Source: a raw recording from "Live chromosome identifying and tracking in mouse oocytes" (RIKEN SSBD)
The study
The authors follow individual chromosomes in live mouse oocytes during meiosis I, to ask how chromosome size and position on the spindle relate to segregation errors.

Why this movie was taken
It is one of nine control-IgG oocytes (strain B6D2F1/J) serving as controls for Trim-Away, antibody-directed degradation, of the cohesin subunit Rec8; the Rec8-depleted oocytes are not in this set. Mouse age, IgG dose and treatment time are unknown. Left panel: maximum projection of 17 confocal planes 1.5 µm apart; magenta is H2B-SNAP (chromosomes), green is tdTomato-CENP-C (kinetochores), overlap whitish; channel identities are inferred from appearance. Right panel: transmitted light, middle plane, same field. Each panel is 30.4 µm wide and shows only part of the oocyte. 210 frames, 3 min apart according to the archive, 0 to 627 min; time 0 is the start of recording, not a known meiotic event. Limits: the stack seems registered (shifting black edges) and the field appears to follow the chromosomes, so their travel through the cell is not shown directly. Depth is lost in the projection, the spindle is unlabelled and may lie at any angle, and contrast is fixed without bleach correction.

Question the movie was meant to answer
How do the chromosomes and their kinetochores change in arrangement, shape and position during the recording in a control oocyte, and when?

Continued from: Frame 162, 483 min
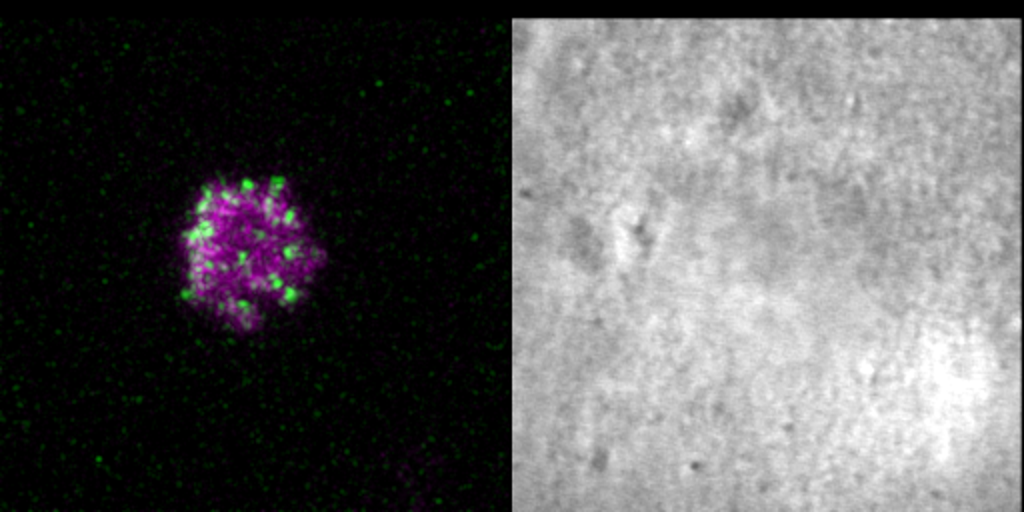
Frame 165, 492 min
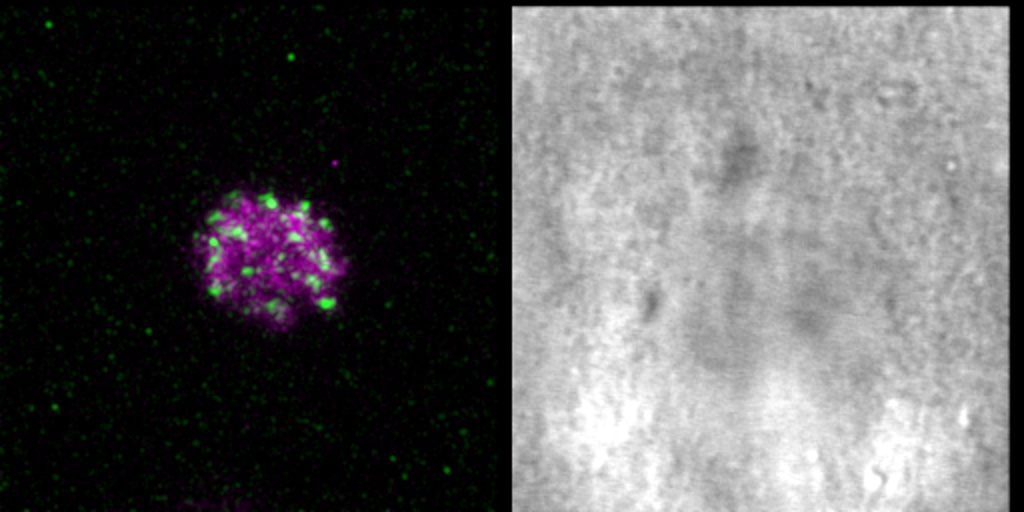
The oocyte is still holding this homologue set as one compact, condensed mass, almost an hour after separation began. No chromosome leaves the group and no second-division plate forms. The disc stays about 8–9 µm across, and its most visible change is that the small lobe on one edge draws in by 492 min, making the outline rounder. Slight tilt or local chromosome repacking could do this.

CENP-C remains in bright spots around the rim and across the face, several of which can be followed through the interval, and its level relative to H2B is unchanged. The kinetochores therefore stay in the same packed arrangement.

Faint H2B, probably the partner set, stays in view near the field edge through the interval, about 15–16 µm away, and swings round the disc from its direction at 483 min. The disc's spot pattern does not turn by a similar amount, so the partner may be drifting or rolling independently, perhaps inside a polar body. Because only its faint margin is visible, this remains tentative.

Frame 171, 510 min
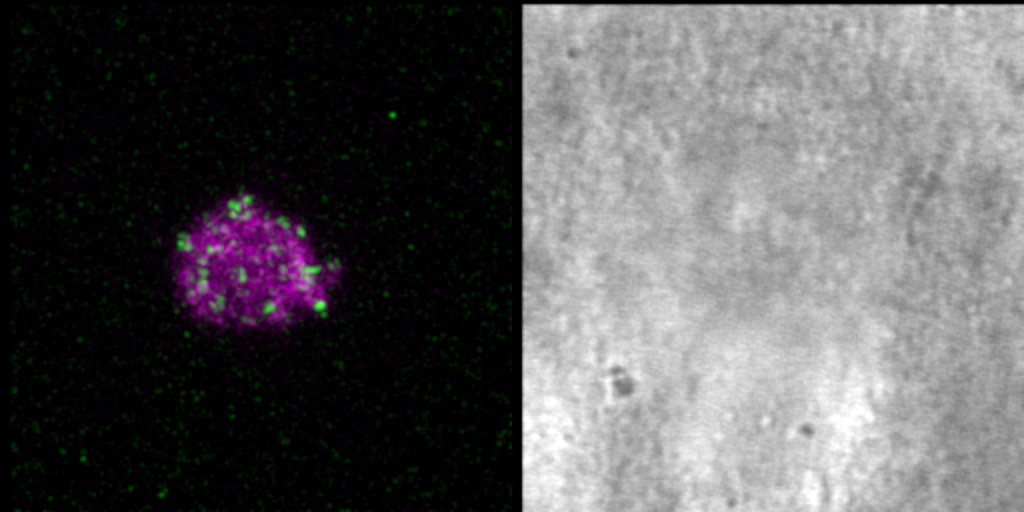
The oocyte still holds this homologue set as one condensed mass about 75 minutes after anaphase onset, but its CENP-C is now falling. Between 504 and 510 min CENP-C relative to H2B drops by almost a third, after staying level since 462 min, and both the spots and the label between them dim. At 510 min the disc has the same area and H2B brightness as at 489 min, so depth or tilt does not explain the loss. CENP-C is probably leaving the chromosomes as the oocyte begins to prepare the second division.

The set also tilts and partly tilts back. It stays about 9–10 µm wide, but its height falls gradually from about 8 to 6.5 µm between 492 and 501–504 min, then recovers by 510 min. During the narrowing, many CENP-C spots crowd along the margin away from the partner set, as expected if kinetochores still lie mainly on one face of a plate viewed obliquely. The reversal argues against lasting compaction.

The partner's H2B lies about 15–18 µm away at 495–498 min, is faint at 504 min and is gone by 507 min. By 510 min, CENP-C-bearing chromatin projects slightly at two points of the rim, but no chromosome has clearly left the group, and no second-division plate is established.

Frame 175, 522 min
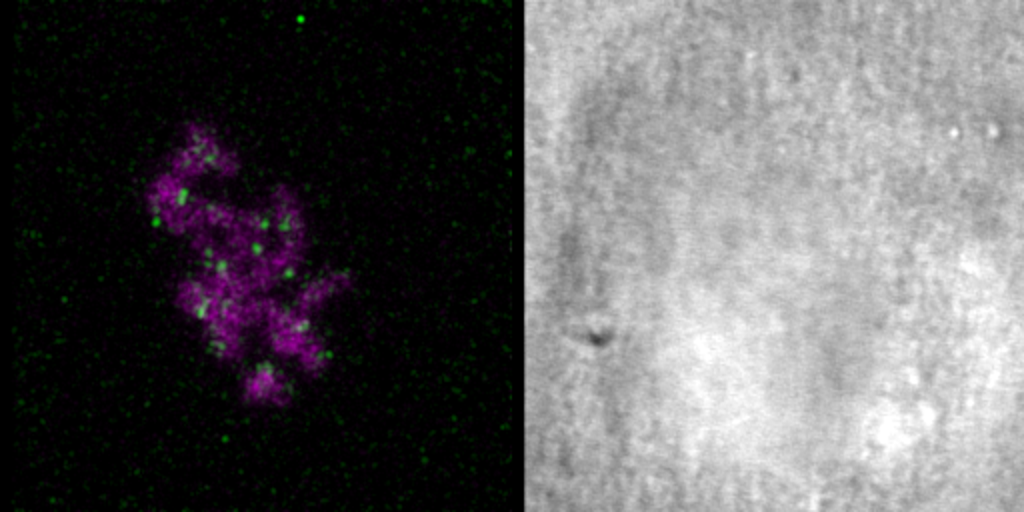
The oocyte is now opening the compact homologue set into dispersed chromosomes, probably because microtubules of a second-meiotic spindle are spreading them, about 80–90 minutes after anaphase I onset. The set lengthens steadily, from about 8 to 10.5 µm by 513 min and 17 µm by 522 min. Tilt alone cannot explain this, because from 513 min the length exceeds any dimension seen since the set became compact and real gaps open, first near the upper end at 516–519 min.

The rim projections at 510 min now look like the start of dispersal: the upper one extends into a hooked arm and the flank one persists as a spur. By 522 min one body stands apart at the lower end with CENP-C on its inward side, as expected if a spindle pushes chromosome arms outward while holding kinetochores.

CENP-C continues the fall that began just before the set opened. By 516 min it is at half its compact-disc level relative to H2B, whose total is unchanged, and then it levels off, leaving fewer and dimmer spots. The loss is therefore probably real, but sister cohesion cannot be judged.

H2B stays condensed, and no plate forms. This favours prometaphase II in the retained set, although polar-body chromosomes can also scatter.

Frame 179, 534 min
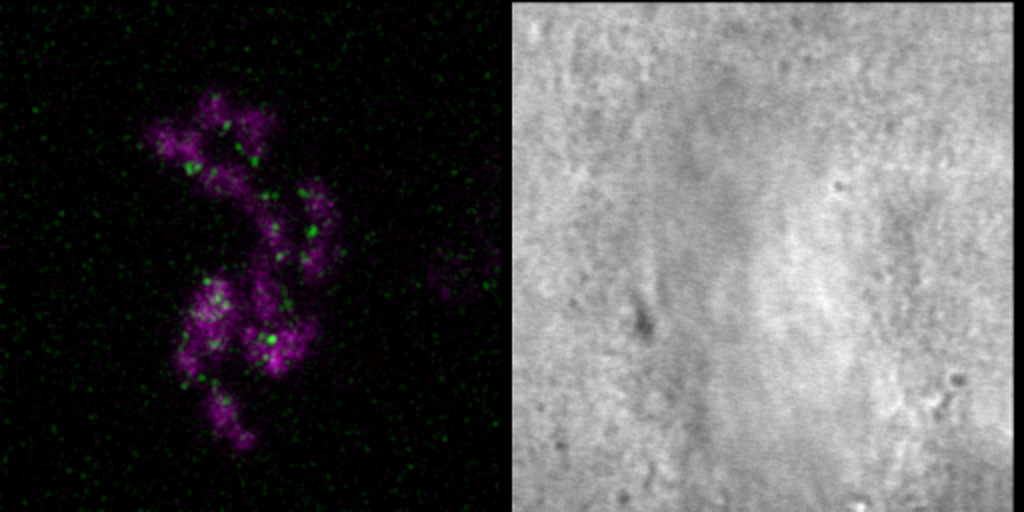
The oocyte is continuing to spread this set along one axis without aligning it, so prometaphase II remains the best reading. The set lengthens from about 17 to 21–22 µm by 531 min and then levels off, while gaps open its interior, most clearly from 525 to 528 min. The flank spur detaches by 528 min, and by 534 min it appears to line up with a neighbouring body as a separate column. The rest forms a bent chain of condensed clumps.

Several outer bodies carry CENP-C toward the group's interior, including the column and the lowest body. This strengthens the idea that microtubules hold kinetochores inward while pushing arms out, although the spindle is unlabelled.

The probable partner set reappears at 528 min as a faint band about 9 µm long, then shortens and fades as it presumably moves in depth. That length matches the earlier disc seen edge-on, so the partner may still be compact. This unequal behaviour would fit a polar-body set, but does not prove it.

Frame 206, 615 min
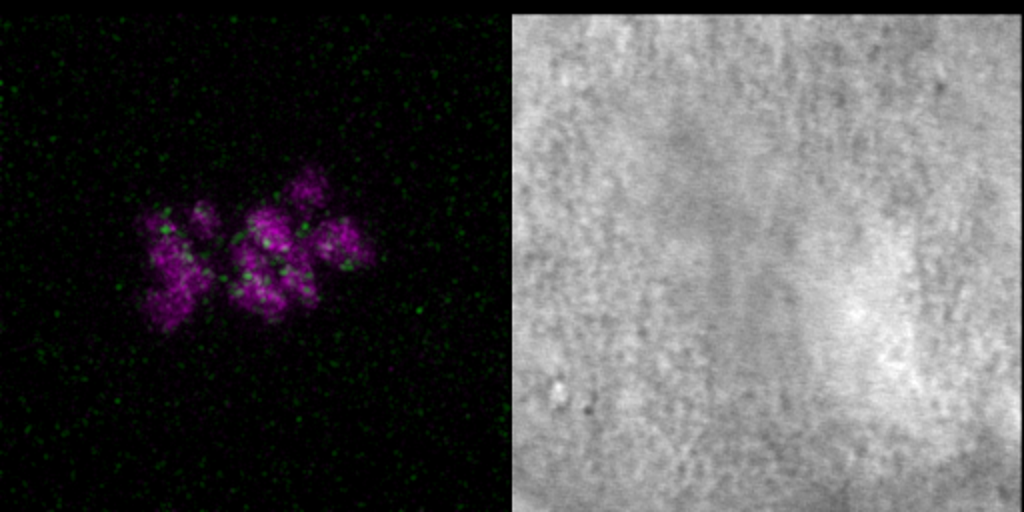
The oocyte is drawing its dispersed chromosomes back together, which fits congression on a second-meiotic spindle, but it has no clean metaphase II plate three hours after anaphase I onset. The chain is already regrouping at 546 min, while one body detaches and stands far off, with CENP-C on its inward side. That body stays several micrometres away until 555 min, then rejoins the group within about 9 min, as a chromosome newly captured by the spindle might. The set's greatest length falls from about 20 µm at 555 min to 16 µm at 561 min and 14 µm by 588 min, when it forms an oblique, crowded band. Thereafter it stays about 13–14 by 10 µm, so gathering is mainly early and then slows.

Kinetochore attachment and balanced forces on the arms probably drive this. Fine streaks in the smooth, granule-free zone at 561–576 min may be spindle fibres. This ordered regrouping favours a retained set in prometaphase II over passive scattering in a polar body. Faint, small H2B about 13–15 µm away at 543–546 min is probably part of the partner set.

At 615 min a gap splits the band into two uneven groups. CENP-C lies within both without clear poleward leading, so uneven congression or tilt is likelier than anaphase II, which normally awaits egg activation.

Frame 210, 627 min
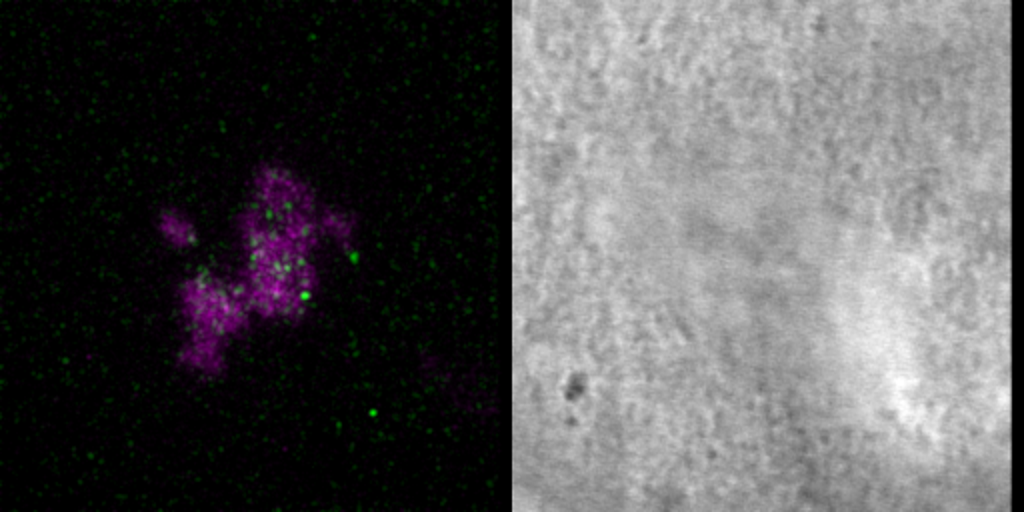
The oocyte ends the recording with its second-meiotic chromosomes still rearranging in what is probably prometaphase II, about 190 minutes after anaphase I onset. The gap seen at 615 min closes by 618 min, so it reflected uneven congression or tilt rather than anaphase II. By 621–624 min the chromosomes form a bent, crowded band, and by 627 min two broad clumps remain connected. The set still spans about 13–14 µm, so the earlier gathering has stalled.

Some chromosomes remain outside the group. One body stands off a flank at 627 min with CENP-C on its inward side, while another opposite has a CENP-C spot near its outer edge. Unequal kinetochore pulling and forces on the arms could keep them there, but tilt may contribute. H2B looks smoother at the end, probably from depth blur rather than decondensation.

Faint H2B returns about 14 µm away by 624–627 min, probably the partner set. Abscission and polar-body identity remain unproven.

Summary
The oocyte completes meiosis I and re-enters a prometaphase-like state. Its germinal vesicle breaks down between 21 and 27 min, CENP-C briefly floods the chromatin (peak 36 min), and chromatin resolves into condensed bivalents by 81 min. CENP-C then fades from the arms, leaving sharp kinetochore spots. In each bivalent, crossovers and arm cohesion resist kinetochore pulling, so opposing pulls stretch it. CENP-C at opposite tips shows this orientation in several bivalents by 186–198 min and in most visible ones by 249 min. Congression lags: an oblique, crowded band forms at 330–354 min, loosens, then narrows to about 13 µm by 405 min, never giving a clean plate.

One homologue pair probably parts at 429–432 min; the rest separate by 435–438 min, about seven hours after envelope breakdown, presumably through separase, and the sets are at least 24 µm apart by 444–447 min. One set enters a protruding lobe. The other stays a compact, CENP-C-rich disc from about 456 to 510 min, loses half its CENP-C relative to H2B between 504 and 516 min, and disperses to 21–22 µm by 531 min. It regroups to about 14 µm by 588 min, then stalls, probably in prometaphase II. Spindle, Rec8 and separase are inferred.

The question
The movie answers this partly. The order of rearrangements is clear: perinucleolar chromatin with clustered CENP-C (0 min), scattered bivalents (81 min), stretched bivalents with CENP-C at opposite tips (186–249 min), an imperfect band (354–369 min), and parting sets (435–438 min). One set's later compaction (456–510 min), dispersal (513–534 min) and partial regrouping (537–627 min) are also visible. CENP-C changes with stage: it rises on chromatin after envelope breakdown and again after anaphase, and falls as chromosomes spread.

Projection and overlap prevent counting 20 bivalents, judging each attachment or checking sister cohesion. Registration hides travel through the cell, and rolling confuses tilt with movement. The set in the lobe is probably in the polar body, but abscission and segregation accuracy remain unresolved. One control oocyte cannot show what Rec8 loss changes.

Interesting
1. Most bivalents appear bi-oriented hours before they congress; one outlier with CENP-C at opposite ends stays outside the group from about 297 to 348 min. Equal tension may not specify the equator, so forces on arms may matter. Confidence is moderate. Three-dimensional tracking with labelled microtubules and cold-stable fibre staining, with and without inhibition of the chromokinesin Kid, would test this.

2. The oocyte enters anaphase without a clean plate, and one homologue pair probably separates first, at 429–432 min. Two other controls also show broad sets just before anaphase, though tilt may contribute. The checkpoint response to a few misaligned chromosomes is reported to be weak in oocytes (PMC3898714), while a weakly linked bivalent may yield early. Confidence is high for the imperfect band, moderate for early separation. Imaging Mad2, securin and a separase sensor at shorter intervals in more oocytes would test it.

3. The compact set holds for nearly an hour, then lengthens from about 8 to 17 µm within 12 min of 510 min. Its CENP-C starts to fall about 6 min earlier, while H2B is steady, and two other controls show a similar fall near dispersal. Returning CDK1 activity or spindle II assembly may trigger both. Confidence is high for the fall, low for its cause. Imaging CENP-C with tubulin and a CDK1 sensor, plus nocodazole added after anaphase I, would test it.

